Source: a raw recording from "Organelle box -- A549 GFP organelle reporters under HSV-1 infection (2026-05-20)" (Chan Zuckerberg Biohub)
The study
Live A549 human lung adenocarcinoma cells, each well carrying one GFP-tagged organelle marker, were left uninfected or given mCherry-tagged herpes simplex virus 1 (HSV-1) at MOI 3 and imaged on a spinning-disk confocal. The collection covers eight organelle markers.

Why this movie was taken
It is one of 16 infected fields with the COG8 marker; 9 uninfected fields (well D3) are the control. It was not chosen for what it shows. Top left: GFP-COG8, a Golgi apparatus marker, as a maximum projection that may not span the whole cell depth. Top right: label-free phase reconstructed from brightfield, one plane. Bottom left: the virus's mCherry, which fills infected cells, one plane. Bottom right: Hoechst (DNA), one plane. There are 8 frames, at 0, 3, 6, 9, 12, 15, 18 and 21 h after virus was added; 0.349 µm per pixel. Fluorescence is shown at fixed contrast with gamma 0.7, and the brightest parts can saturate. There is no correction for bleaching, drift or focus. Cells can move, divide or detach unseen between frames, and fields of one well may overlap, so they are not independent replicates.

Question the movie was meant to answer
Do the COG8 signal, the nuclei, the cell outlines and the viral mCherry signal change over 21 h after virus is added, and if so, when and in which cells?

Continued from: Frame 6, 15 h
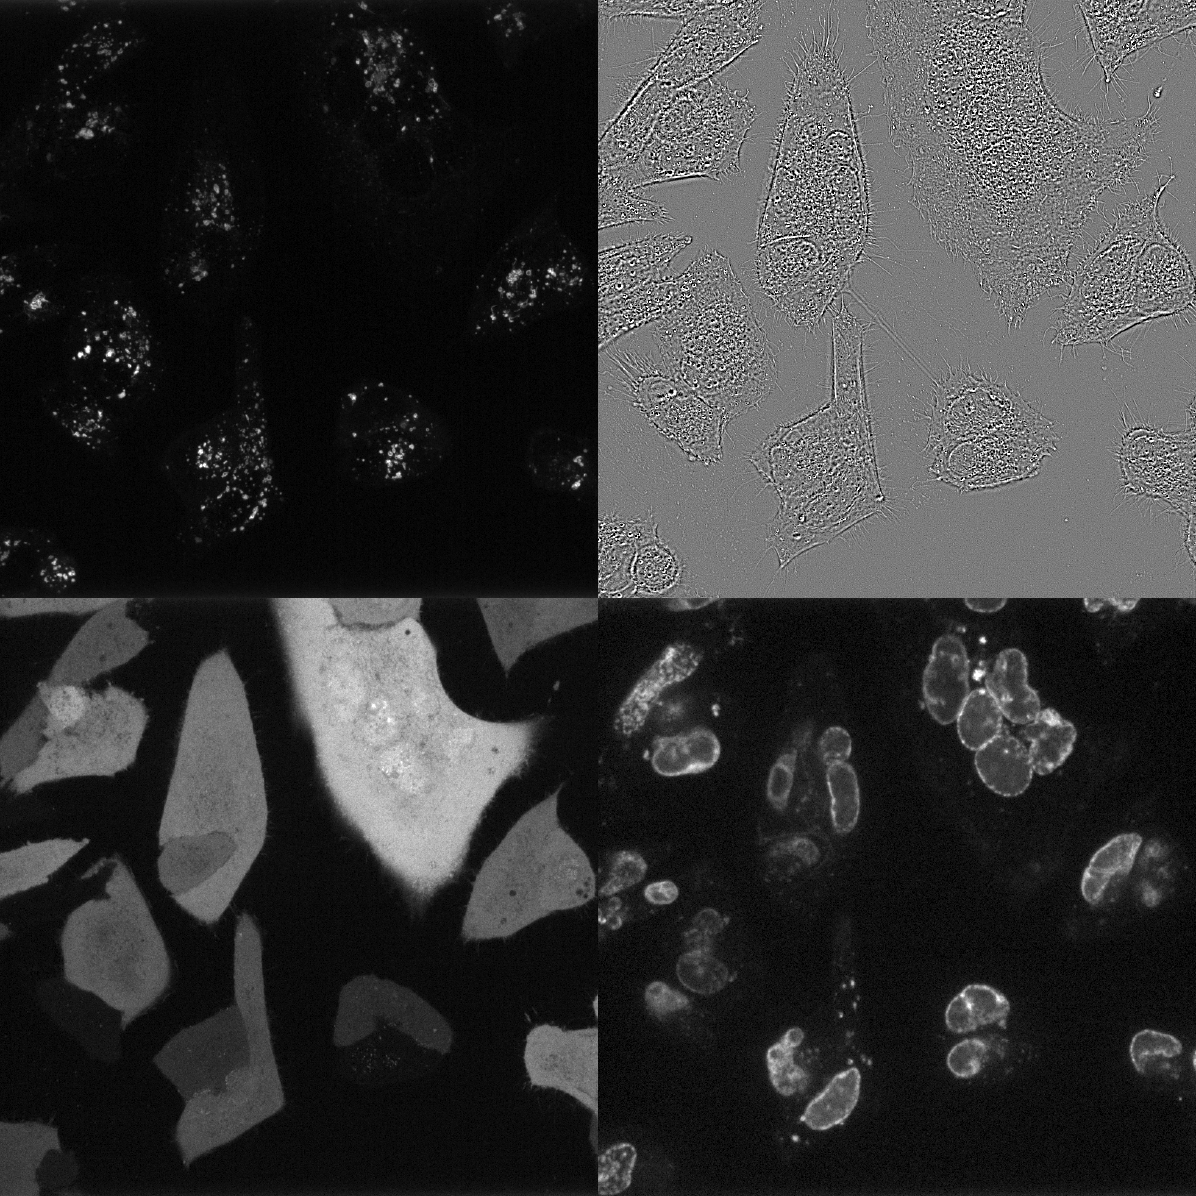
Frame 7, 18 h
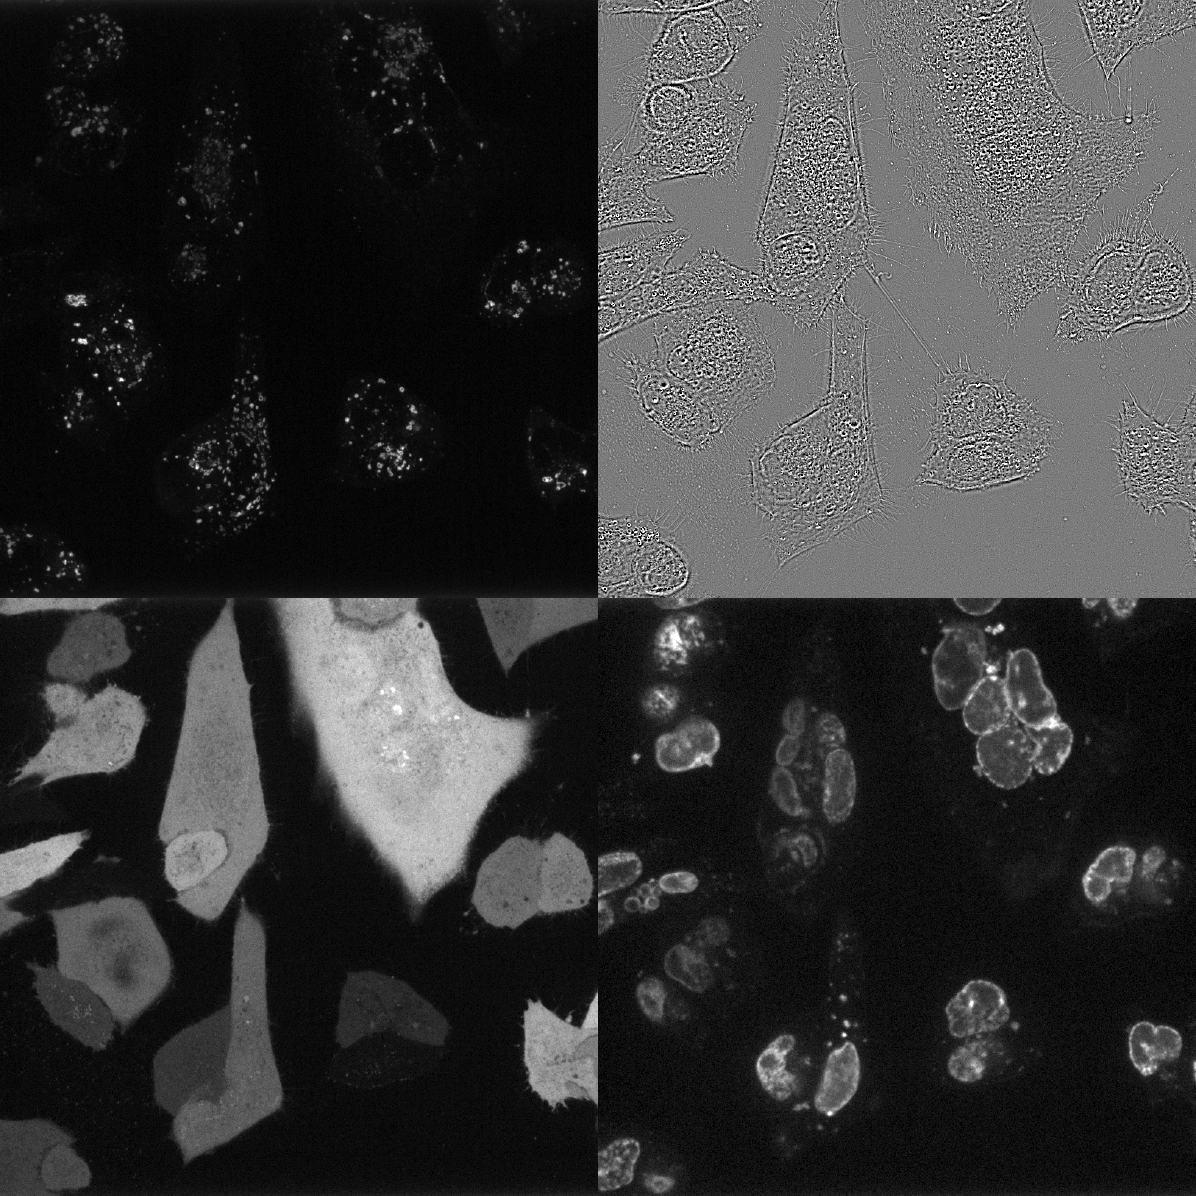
Late cell rounding is selective rather than general. The right-hand pair pulls in from an angular sheet to two rounded bodies, its area falling by about a quarter to 1,070 µm²; a sharp mCherry boundary, with levels now differing only modestly, argues against fusion. In the upper left, one cell has drawn in and its long, coarsely clumped nucleus has become round. The first infected cell stays small and round, its mCherry still a distinct patch, which weakens the fusion alternative. The tall cell and the multinucleate mass do not shrink, and most cells remain spread. Weakened adhesion and cytoskeleton late in lytic infection could explain the rounding.

The lower-left holdout has brightened strongly and its nucleus looks dimmer and partly hollow, supporting delayed infection, though focus is still soft. The compact-Golgi cell from the left edge now extends toward the tall cell's base with very faint mCherry. The small cell overlapping that base has gone from dimmer to brighter than its host.

In the tall cell, COG8 bodies have become finer and dimmer, probably through further Golgi breakdown; uninfected fields don't lose COG8 over these hours, so bleaching is unlikely. A row of rimmed nuclei, mostly out of the plane at 15 h, is visible again. In the multinucleate mass, mCherry granules persist in the nuclei. The lower pair barely changes.

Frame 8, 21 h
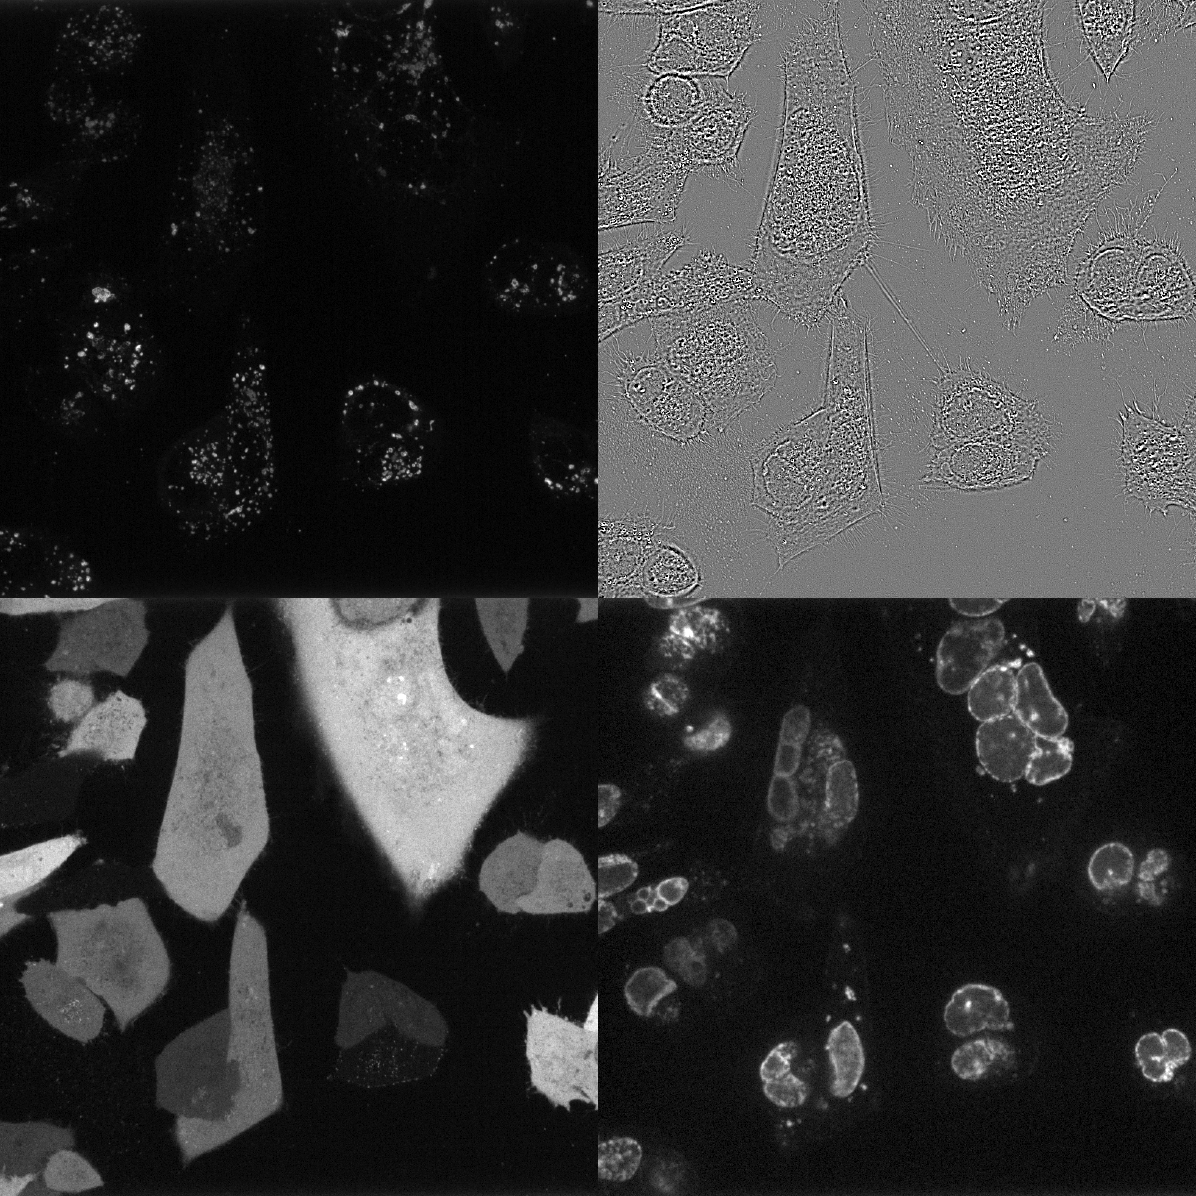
HSV-1-driven fusion probably claims another cell. The small, brighter cell at the tall one's base has lost its outline, separate mCherry level and local COG8 bodies. mCherry is now almost even across the tall cell apart from a small dark patch, and a grainy Hoechst mass has appeared among its nuclei. Mixing of cytoplasm explains this well, though the small cell could have detached. The several rimmed nuclei persist, as expected for a cell built by earlier fusion.

Beside the first infected cell, the brighter neighbour has shrunk and its rimmed nucleus has become small and smudged, fitting late damage or a focus change. The upper-left cell has instead re-spread, so its drawing-in at 18 h wasn't terminal; the right-hand pair contracts a little further.

The former holdout keeps brightening and its nucleus is now hollow with a sharp Hoechst rim, confirming delayed infection. In the lower pair, diffuse reporter stays low, but mCherry puncta multiply over the dim cell and along its edge, possibly virus-derived particles or endosomes. No dispersed Golgi has visibly re-formed; COG8 remains in scattered bodies, dimmest in the large multinucleate cells. One exception never dispersed: the late cell stretching from the left to the tall cell's base still has a compact Golgi and only faint mCherry.

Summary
HSV-1 delivers its genome to the nucleus, expresses its genes there, and remodels host chromatin and membranes. At 0 h, most A549 cells held COG8 in a compact Golgi beside a textured nucleus, with no viral mCherry. Reporter appeared in one cell at 3 h, several by 6 h, most by 9 h and nearly all by 12 h; a lower-left holdout turned positive only at 15 h, and a cell from the left edge was still very faint at 21 h. In other work, onset varies by over 3 h between cells even after synchronised infection [PMC5671993].

From 6 h, chromatin cleared from nuclear interiors, leaving Hoechst-positive rims and, in some, thin internal bands that came and went. This fits replication compartments that grow and merge [PMC2991270], although no viral replication protein was labelled. The first infected cell lost its compact Golgi by 6 h; fragmentation was widespread by 9–12 h and dispersed Golgi had not recovered by 21 h.

Cells retracted mainly between 3 and 9 h, when cover fell from about 83% to 64% of the field. A few rounded at 15–21 h, not always permanently, while most stayed attached and spread. Two multinucleate bodies probably formed by fusion: one from 6 h, a tall one by 9 h.

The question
Yes, all four features changed. mCherry rose from 3 h, first in one cell, then across the field by 12–15 h. Nuclei hollowed from 6 h in positive cells; the holdout stayed smooth at 12 h, was partly hollow at 18 h and clearly rimmed at 21 h. COG8 changed from compact or ribbon-like to scattered bodies, mostly between 6 and 12 h. Outlines retracted by 9 h, with selective rounding later.

Two uninfected fields showed no mCherry, kept largely compact Golgi and steady COG8 signal, gained nuclei and closed their gaps. Golgi loss, nuclear hollowing and retraction therefore belong to the infected well, whereas Hoechst dimming occurs in both and isn't informative. The holdout (12–21 h) best links Golgi and nuclear change to infection, and the late compact-Golgi cell supports it. Sampling every 3 h, crossing cells and focus limit timing and identity; retraction of reporter-negative cells could reflect early infection or pulling by neighbours.

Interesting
1. Fusion appears selective. The two multinucleate bodies share mCherry among clustered nuclei, and the tall one probably absorbed a small cell at 21 h, while other touching cells keep sharp mCherry boundaries. Cell fusion is rare with most wild-type HSV-1 and is favoured by changes in gB, gK, UL20 or UL24 [PMC5962101]; local glycoprotein activity or cell susceptibility might decide it here. Confidence: moderately high for both bodies, lower for the 21 h event. Test: mix cells carrying different cytosolic dyes, image in 3D every few minutes, and sequence viral fusion genes.

2. Reporter level and disease stage separate. The lower pair has hollow nuclei and broken Golgi at 15 h despite low mCherry that stays nearly flat from 9 h. Reporter expression may be weak, or shut down while replication proceeds. Confidence: high for the mismatch, low for the cause. Test: stain ICP4, ICP8 and a late protein in the same cells after imaging.

3. The multinucleate mass's Golgi opens into a branching network (6 h) before breaking up (9 h). In single infected fibroblasts the Golgi instead compacts before late fragmentation, which coincides with loss of the centrosome [PMC7948757]. Here several Golgi may join during fusion, or anchoring may fail before the ribbon is severed. Confidence: moderate for the sequence, low for the mechanism. Test: image microtubules and cis- and trans-Golgi markers rapidly, with electron microscopy and a replication inhibitor.

